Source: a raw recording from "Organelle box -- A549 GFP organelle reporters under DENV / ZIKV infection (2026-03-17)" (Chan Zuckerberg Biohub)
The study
Live A549 human lung adenocarcinoma cells, each well carrying one GFP-tagged marker (NPM1, H2BC21, ACTB, SLC3A2 or G3BP1), are imaged in 3D every 6 h on a spinning-disk confocal, either uninfected (two replicate wells) or infected with Dengue or Zika virus.

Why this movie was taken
It is one uninfected control field (well B4) among 17 control fields (wells A4, B4) and 9 Dengue fields (well C4) listed for this marker, for comparison across conditions; it was not chosen for what it shows. Left panel: GFP-tagged SLC3A2, a plasma membrane marker, as a maximum projection that may not span the full cell depth (gamma 0.7, fixed contrast; brightest parts can saturate). Right panel: same field, label-free phase reconstructed from brightfield, one plane. 0.353 µm per pixel. Only 5 frames, at 0, 6, 12, 18 and 24 h after the first; cells can move, divide or detach unseen between them. No correction for bleaching, drift or focus was added. No channel reports infection, and virtual-stain channels are not shown. Fields of one well may overlap and are not independent replicates.

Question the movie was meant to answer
Without virus, what do cell shape, cell coverage and the SLC3A2 signal look like over 24 h, as a reference for infected wells?

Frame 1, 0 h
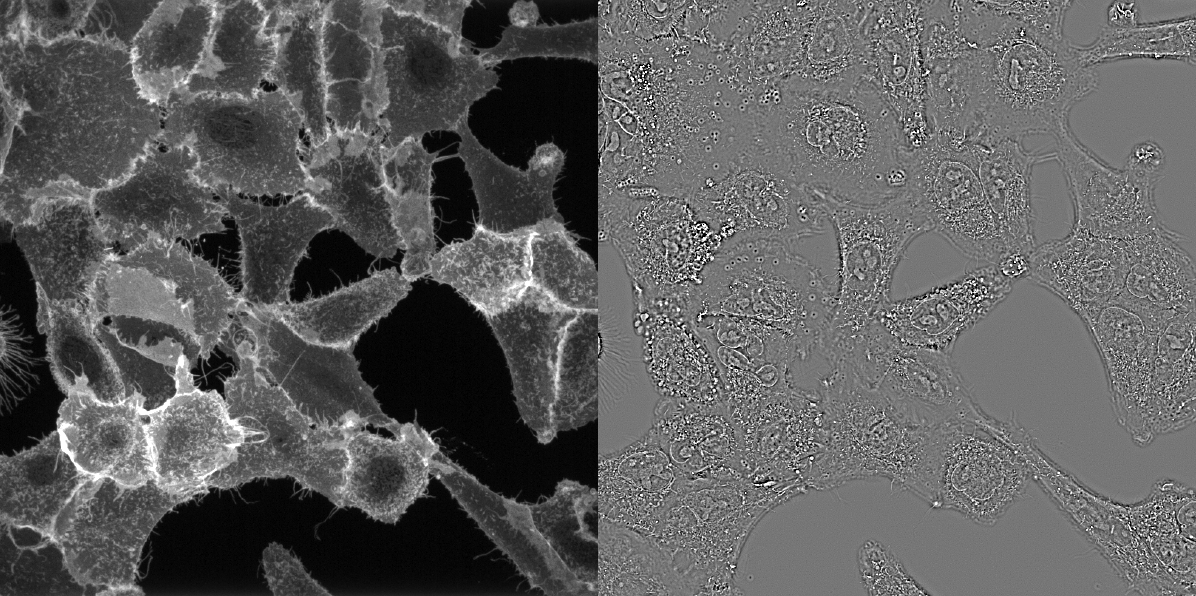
These A549 cells, an epithelial lung adenocarcinoma line, carry GFP on SLC3A2 (CD98 heavy chain), a single-pass glycoprotein. In other work it pairs with light chains such as LAT1 or xCT to bring amino acid transporters to the surface, and it also binds integrin β subunits, linking nutrient uptake to adhesion. The signal therefore outlines the cell surface, and its local brightness partly reflects how much membrane is stacked or folded there, not only SLC3A2 abundance. Without virus, this field asks how shape, coverage and surface signal drift through 24 h of ordinary growth and migration.

At the start, the cells form a well-attached but incomplete sheet, with cell-free gaps that leave room to spread. SLC3A2 marks short surface projections, probably microvilli, and fine filopodia or retraction fibres along free edges. Contacts between neighbours shine as lines where two membranes meet, and brighter patches probably mark lamellae overlapping other cells. Expression or cell height may differ: flat cells are dim, while a compact adjoining pair is very bright, possibly recent daughters, though no division was seen. Phase shows intact nuclei with nucleoli and granular cytoplasm, vesicle-rich in some cells. A few small round SLC3A2-positive bodies sit at cell margins, but most cells look healthy.

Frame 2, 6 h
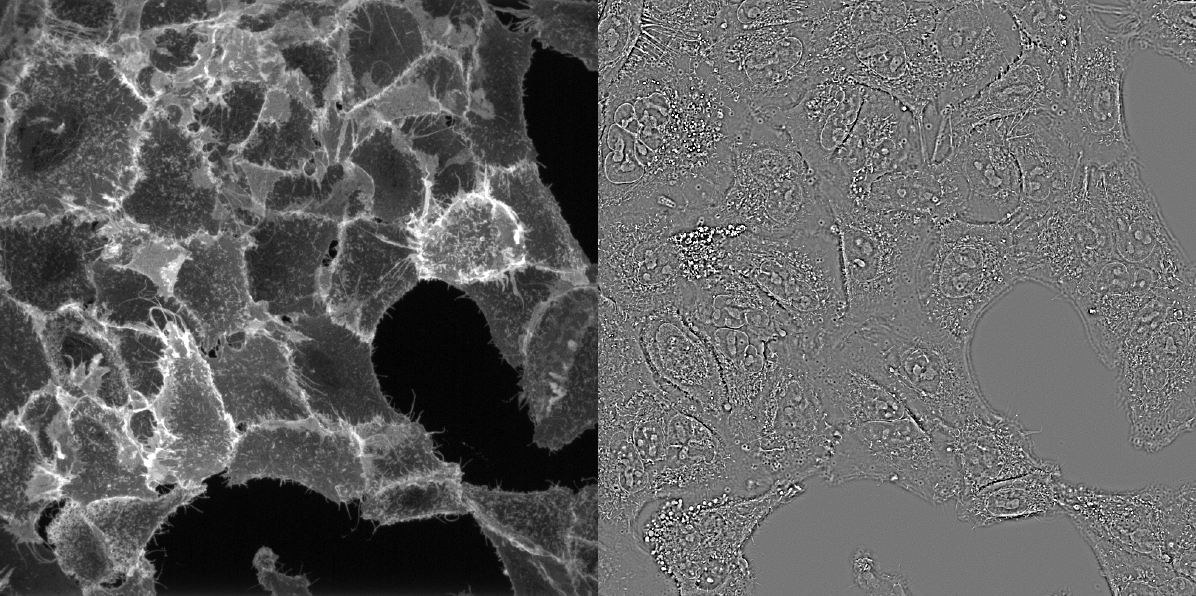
The cells are knitting into a more continuous sheet, probably by crawling and spreading into free space. The small gaps between central cells and the one at the left edge have closed, taking bare ground from about 23% to 17% of the field. The two largest gaps have hardly changed, each losing less than a tenth of its visible area, and the tapered cell standing in the lower one has shrunk back to a ragged stub. Six hours allows substantial rearrangement, so many cells cannot be matched one to one, and proliferation may also contribute.

As they crowd, the cells share more border. SLC3A2 traces more contact lines and smooth, brighter sheets that probably mark lamellae sliding over neighbours, where projection adds their membranes together. A very bright cell with dense surface projections now borders the central gap, sending straight fibres across an adjacent cell; these could be filopodia or retraction fibres. Phase shows no condensed chromosomes there, so thickness, membrane folding or expression explains its brightness better than mitosis.

The earlier bright pair is no longer compact: an elongated bright cell with finger-like processes occupies the place of one and a dimmer, flatter cell that of the other, consistent with respreading but not proof of recent division. Granule-rich cells persist without widespread detachment.

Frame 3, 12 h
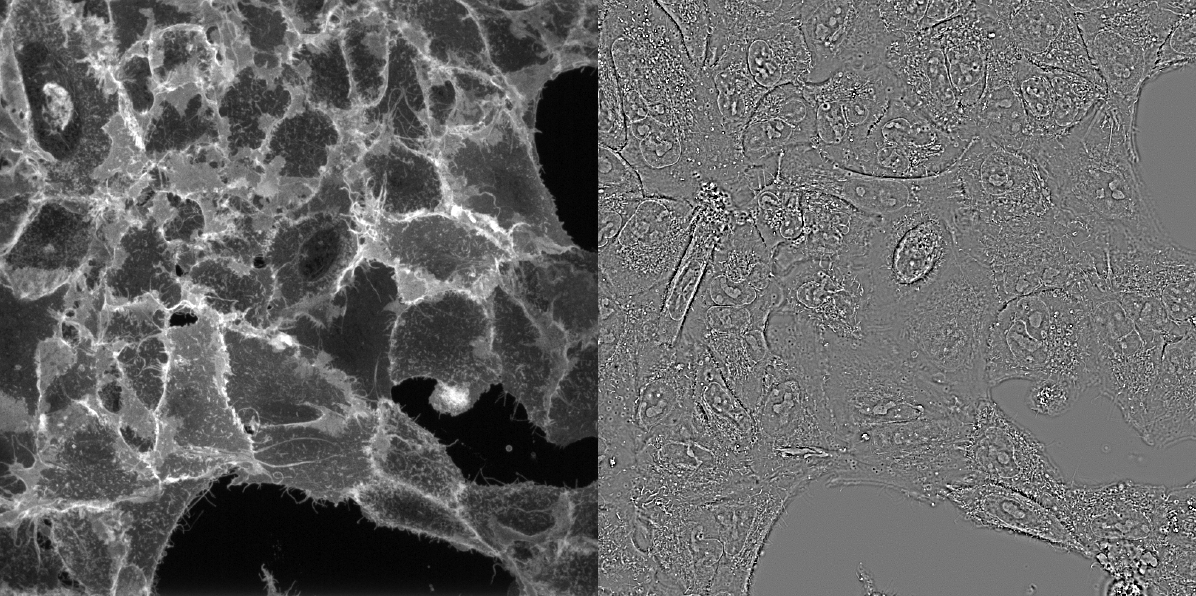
The sheet keeps filling in, mainly by cells spreading into the central gap, which has lost more than half its visible area. Its upper margin has advanced, and a broad, nucleated cell with sparse surface projections now covers ground that was bare at 6 h. Closure is uneven: the large lower gap has shrunk by only about a tenth, and the stub of the cell that stood in it has drawn back to a thin wisp.

The very bright cell that bordered the central gap at 6 h has given way to a broader, dimmer one with bright edges. The elongated bright cell is probably still in place, since a cell of the same tapered outline stands there, wider and slightly dimmer. If these are the same cells, respreading has flattened their stacked and folded membrane, which favours shape over lasting differences in SLC3A2 expression. In the crowded upper left, patchy smooth sheets suggest more overlapping lamellae.

In the centre, phase shows one oval nucleus with a sharp outline and coarse texture, possibly prophase, though no aligned chromosomes are visible. A small, granular SLC3A2-positive body now sits at the gap edge, probably a cell fragment or a large bleb. At the lower right border of the field, phase also shows rough, highly granular raised bodies, possibly one or more dying cells, with little matching SLC3A2 signal, so they probably lie above the projected depth. The cells around both remain attached, so loss looks local at most.

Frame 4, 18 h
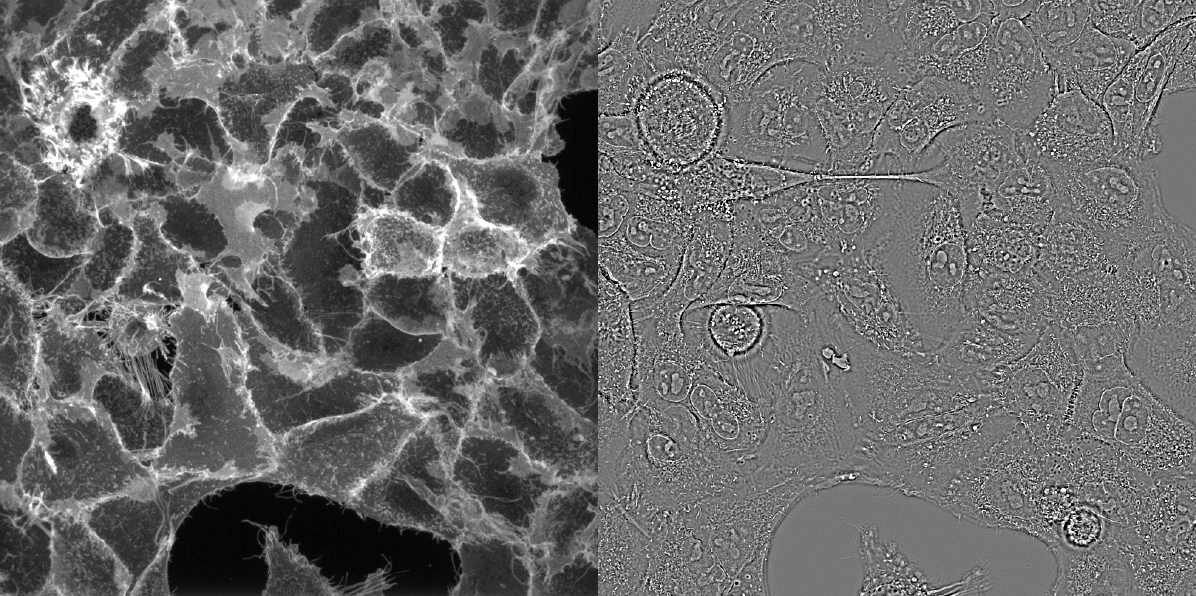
The sheet has now sealed the central gap: cells that bordered it at 12 h have probably spread across it, and its last part is covered by thin, dim membrane rather than bare substrate. The large lower gap, slow to close before, loses about a quarter of its area: it narrows from its right side while a cell from below pushes in a spiky protrusion, where only a thin wisp reached at 12 h. The granular body at the central gap edge is gone, so its fate is unknown.

Some cells have rounded up. In the upper left, a large round cell, about 31 µm across, keeps a fringe of SLC3A2-rich projections; its dark centre probably means its top lies above the projected depth, not that it lacks SLC3A2. A smaller one, about 18 µm, is tethered by straight fibres, probably retraction fibres, with small openings in the sheet beside it. Both fit mitotic rounding, but no chromosome plate is resolved, so detachment remains possible. A third round body, about 14 µm and with coarse contents, sits to the right of the lower gap against a heap of granular material; its size and setting fit a dying cell at least as well as a mitotic one.

Right of centre, two compact, bright cells share a strong border and could be recent daughters: together they fill much the same ground as one broad, bright-edged cell did at 12 h, though no division was seen. They cannot be linked to the possible prophase cell, whose position a flat, dim cell now occupies.

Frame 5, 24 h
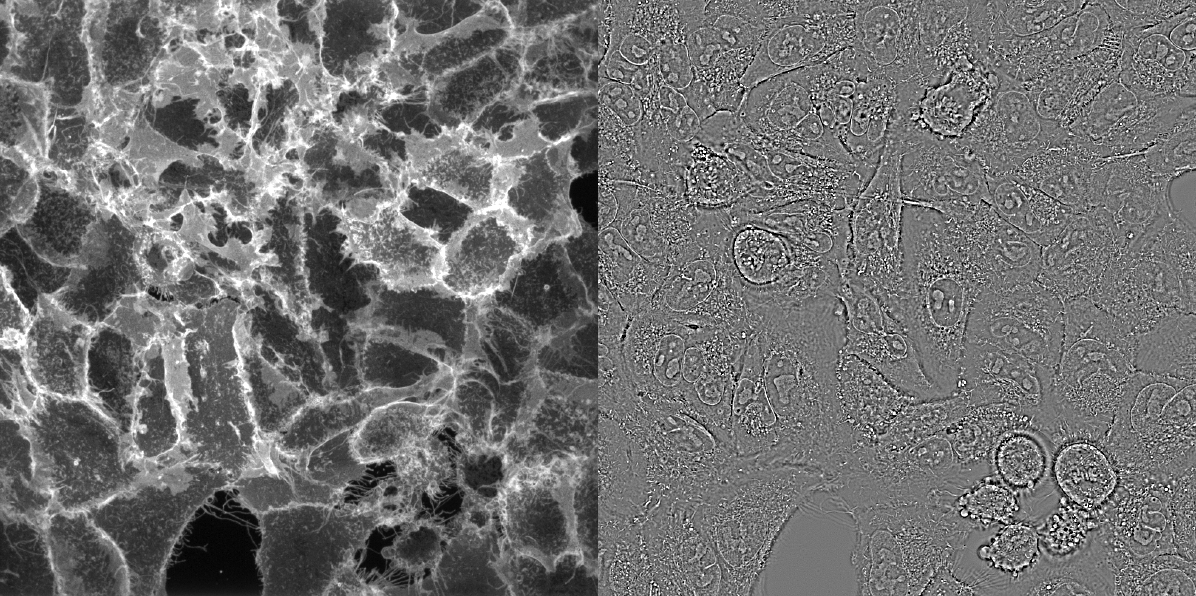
The sheet is close to confluent, with only about 2% of the field still bare, and spreading and local rounding now go on side by side. The lower gap closes fastest in this interval, losing about two thirds of its area: a broad, nucleated cell, possibly the one that pushed in at 18 h, occupies much of it. The gap at the right edge has almost closed. In the crowded upper centre, SLC3A2 marks more scalloped sheets, probably lamellae overlapping neighbours.

To the right of the lower gap, about five cells have rounded up where phase showed one small round body at 18 h. SLC3A2 shows small new gaps there, crossed by probable retraction fibres. Two are smooth, about 20 µm across, and could be mitotic; the rough, lobed ones look more like blebbing or dying cells, but neither fate is proven. In the upper left, the large round cell has left its place, through respreading, movement or detachment. A smooth round cell about 19 µm across lies some 27 µm from where the smaller one stood at 18 h and may be that cell after moving. Phase also shows two rough-edged, raised cells in the crowded upper part of the sheet, so rounding is not confined to the lower cluster.

The bright pair persists with dense, microvillus-like projections and a nucleus with visible internal structure in each, not condensed chromosomes, so lasting differences in surface folding or SLC3A2 level probably contribute too. Local rounding therefore occurs without virus.

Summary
SLC3A2 sits at the cell surface, so its signal shows how A549 cells spread, touch and fold their membranes. At 0 h the cells formed an attached but gapped sheet. By 6 h they had closed several small gaps, while the two largest hardly changed. The central one then lost more than half its area by 12 h and was covered by 18 h. The lower gap shrank slowly until 12 h, as a cell standing in it drew back, then mostly closed by 24 h as a cell from below probably spread into it. Crawling and spreading explain much of this. Division probably contributes, but none was caught; the best hint is a bright pair at 18 h on the ground of one 12 h cell.

As free space ran out, cells shared more borders and their lamellae probably overlapped more: the patchy smooth sheets of signal, already present at 0 h, became widespread. Rounded cells became prominent at 18 h. By 24 h about five clustered beside the lower gap, with one smooth round cell and two rough, raised ones in the upper part of the sheet.

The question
The movie answers partly. Without virus, cells change from spread, gap-edged shapes (0 h) to crowded, many-sided ones (18 and 24 h). Cell-free area falls steadily, from about 23% to 17, 12, 6 and 2%. Three other uninfected fields also filled in, from 29-54% bare to between under 1% and 25%, so starting density must be matched before comparing infected wells. SLC3A2 stays at surfaces throughout, and its mean signal over covered ground rises by about 29%, against 2-21% in those fields; more overlap and folding could explain this as well as more protein. Flat cells stay dim and a few compact cells very bright. Rounding, small gaps and probable fragments occur without infection, so none alone indicates virus.

The limits are 6 h intervals and few fields, which may not be independent. Saturation (under 1% of covered area) and projection blur membrane stacking with protein amount, and tall cells may be cut off. Division and death rates cannot be read.

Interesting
1. The late rounding cluster (24 h) mixes smooth cells with rough, lobed ones. Granular raised bodies lay at the nearby field border at 12 h and a small round body stood there at 18 h, so local death may have begun earlier, perhaps alongside mitosis. I am confident of the rounding but unsure of the cause. Imaging every 10 minutes with a DNA dye and a caspase reporter would separate these.

2. A very large, vesicle-rich cell at the upper left, apparently with several nuclei or a lobed one (0 and 6 h), has a bright SLC3A2 patch over its centre at 12 h. A large round cell, about 31 µm across, occupies its place at 18 h and is gone by 24 h. This could be a polyploid cell rounding for division or detaching; identity is moderately likely, fate unknown. Nuclear labelling and frequent full-depth stacks would test it.

3. Neighbouring cells differ strongly in SLC3A2 brightness. Of the two bright cells at 6 h, one had given way to a broader, dimmer cell by 12 h; the other probably stayed in place and dimmed by about a third by 18 h as it spread, while the field as a whole brightened. Folding could explain much of this, with moderate confidence; expression may add to it. A second, uniform membrane dye imaged in full 3D would give SLC3A2 per membrane area.

